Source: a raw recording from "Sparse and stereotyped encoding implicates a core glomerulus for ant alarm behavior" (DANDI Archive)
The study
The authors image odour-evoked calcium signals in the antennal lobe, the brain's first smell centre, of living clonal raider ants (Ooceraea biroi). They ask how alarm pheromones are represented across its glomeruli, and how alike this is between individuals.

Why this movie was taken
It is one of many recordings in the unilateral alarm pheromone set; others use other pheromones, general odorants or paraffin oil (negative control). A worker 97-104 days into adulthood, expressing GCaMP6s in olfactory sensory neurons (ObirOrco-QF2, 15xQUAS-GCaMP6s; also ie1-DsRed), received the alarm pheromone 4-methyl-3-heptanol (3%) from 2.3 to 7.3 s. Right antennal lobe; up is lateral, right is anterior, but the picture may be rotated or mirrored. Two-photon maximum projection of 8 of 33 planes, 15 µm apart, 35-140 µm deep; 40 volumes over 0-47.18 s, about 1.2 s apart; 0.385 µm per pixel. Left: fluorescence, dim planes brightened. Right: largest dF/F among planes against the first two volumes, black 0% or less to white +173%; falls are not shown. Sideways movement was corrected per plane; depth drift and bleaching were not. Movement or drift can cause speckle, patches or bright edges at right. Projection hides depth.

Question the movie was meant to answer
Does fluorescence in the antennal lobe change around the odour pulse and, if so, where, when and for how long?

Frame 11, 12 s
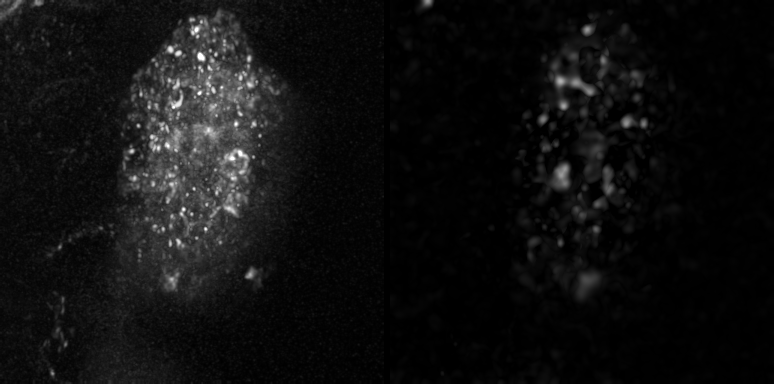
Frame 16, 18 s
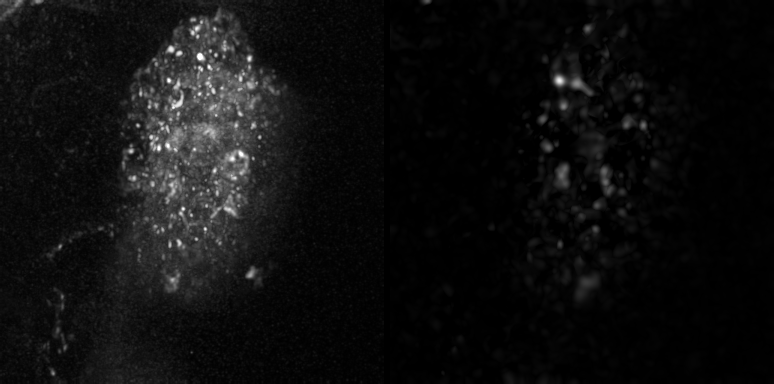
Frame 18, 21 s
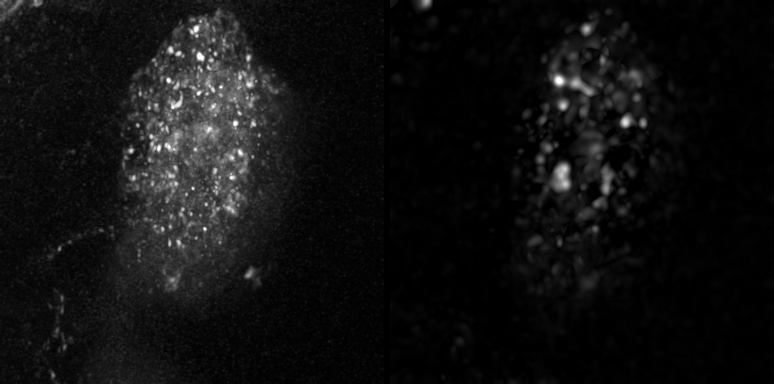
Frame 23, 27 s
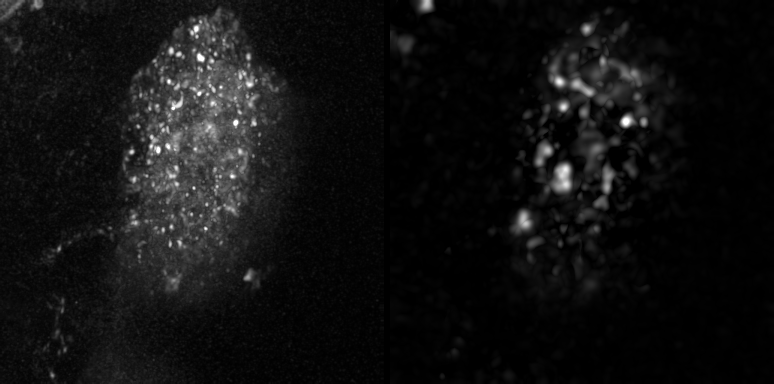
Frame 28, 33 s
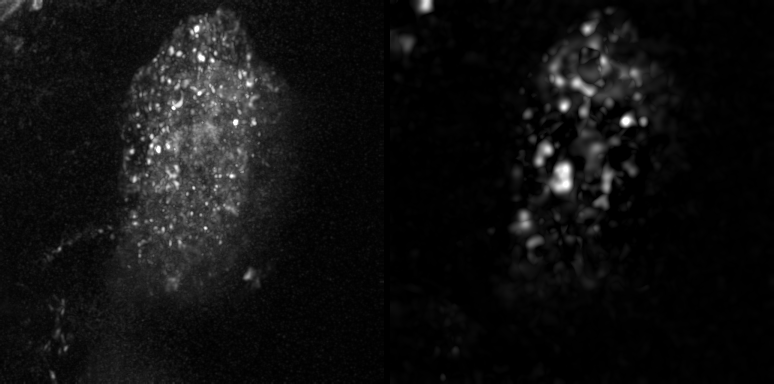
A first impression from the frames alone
A single glomerulus probably responds to 4-methyl-3-heptanol while the rest of the lobe shifts. Seen: a diffuse, glomerulus-sized area is flat through 7 s and rises at 8 s, when the rest of the dF/F map is almost empty. It stays raised through 13 s and then fades smoothly, while the shifting structures dip at 15 s and climb from 19 s. My notes measured about 35% dF/F at peak, a near return to baseline by 38 s, and a rise at the same place and time in a second trial with this odour but not in a ketone trial. Inference: sensory axons of one receptor type, or a few, carry this input. Its independence from the displacement is the best evidence for calcium in the movie. Its identity is unknown.

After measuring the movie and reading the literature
One smell unit brightens after an alarm alcohol
In one ant, a small spot at the edge of the brain's smell centre brightened at about the end of a puff of an alarm alcohol and faded over half a minute in both trials opened (2 of 2), but not in the single trial opened with a stronger related ketone.

Two tests that this claim needs could not be run: a paraffin-oil trial and axial registration of the raw planes. The same-odour comparison in other ants came out 0 of 2.

Sensory axons carrying one odour channel gather in a glomerulus. Here the lobe shifts in depth, so most of the dF/F map is false. One spot at the lower edge differs. It stays at 2-5% through frame 7, reaches 18% at frame 8 and 31-33% at frames 9-12, halves by about frame 20 and nearly returns. Raw-panel fluorescence reaches 1.58 times baseline. It is about 8 µm wide.

In this ant it appeared in 2 of 2 heptanol trials, within 3 px, at the same frame, with traces correlated at 0.92. Of 985 points tested, the five that made their largest step at frame 8 in both trials all lie in this spot. The second trial alone is less striking: its frame-8 step is 15.4% against 13.9% elsewhere.

Could the projection have produced it? The maximum over eight planes hides depth, the planes are 15 µm apart, and nearby structures faded by 40-57%. But frames matched for texture, over the lobe and around the spot, differ in the spot: 18-33% against 2-5%. A focus change is therefore unlikely. The late decay does mix calcium with drift. The projection could also have hidden a response in the ketone trial: local anatomy there matches less well (0.84 against 0.96), so its absence (0 of 1) is weak evidence of selectivity.

Seen, then: a repeatable local rise in one ant. Inferred: calcium, one glomerulus, one receptor type, odour as the cause. I put the whole at about 80%; valve or airflow at pulse end is the main rival.

The onset about a second after the nominal pulse end may suggest an OFF response. A simpler reading is late or weak odour arrival: the laboratory's later paper takes frames 1-5 as pre-response and 9-14 as peak, and movement-prone spots in two other ants given 3% heptanol also fit a frame-8 onset. Against this, 48% ketone responses began at frame 5; odour and concentration are confounded.

The nearest paper opened, PMC11265976, states that PGa responds to the alcohol and not the ketone, and plots time series. The source paper could not be opened. The spot fits that tuning, but its position could not be compared. What is left is its place and timing at 3% in one ant: a sound, ordinary case.

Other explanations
1. Valve, airflow or movement at pulse end: about 12%. For: onset follows the nominal end (7.3 s); the lobe relaxes at frame 8 in the main movie and 9 in the second trial; no paraffin-oil trial. Against: absent at valve closing in the one ketone trial.
2. Axial displacement or a bright structure coming into focus: about 6%. For: 8 planes 15 µm apart, no depth registration, nearby structures fading by 40-57%. Against: texture-matched frames differ in the spot only, and it repeats at one frame.
3. Spontaneous activity: about 2%. Against: same frame in both trials.
Within the odour account: true OFF response about 10%; late odour arrival, low concentration or slow receptor about 90%. Not separable here: odour at the antenna was not measured.

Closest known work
Nearest opened: PMC11265976. Same species, indicator and laboratory; few glomeruli respond; PGa answers the alcohol, not the ketone; its Fig. 3 caption says time series of PGb, PGa and G1-G4 are plotted at 48%. Differs: 14- and 60-day ants plus published 90-day data; glomerulus positions not readable, so identity is open. What is left as new: only the position and late onset of this spot at 3% in one ant.
PMC10334690 (source): not opened, unavailable.
PMC2841603 (opened): Camponotus projection neurons; some glomeruli peak several hundred ms after a 1 s odour ends and return slowly. Differs: output neurons, and a late peak rather than an onset seconds late.
PMC3499765 (opened): Drosophila sensory neurons differ in latency by receptor; single-neuron recordings, different stimuli.
PMC9941220 (opened): identifies both compounds as the putative alarm pheromone, tested by antennal recordings and behaviour; no lobe imaging in the passages read.
PMC13733831 (opened): only 2,027 characters available, no matching passage.

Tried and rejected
- Texture-component regression with step-decay traces: recovers strong ketone glomeruli (onset frame 5) and ranks this ROI in the top 0.5% in both trials, but in the second trial (201,145) scores higher (t 17.3 v 8.7) with onset frame 11, so it is not decisive.
- Frame-8 onset is not unique to this spot across movies: a check fits it at (189,84) and (208,93) in rec_15996786, (282,192) and (168,163) in rec_15992661 and weakly at (174,242) in the ketone trial. Several of these are confounded with movement.
- Ketone spot (161,279) taken as the same glomerulus: rejected, 33 px (13 µm) to the left when the lobe had shifted 4.5-6 px the other way.
- Homologues in other ants: (170,288) in rec_15992661 rises at frames 5-7 to 13% and is brief; the matching region of rec_15996786 fluctuates with movement.
- 'Only this glomerulus responds': not supported. Other rises, for example near (218,190), cannot be separated from displacement.

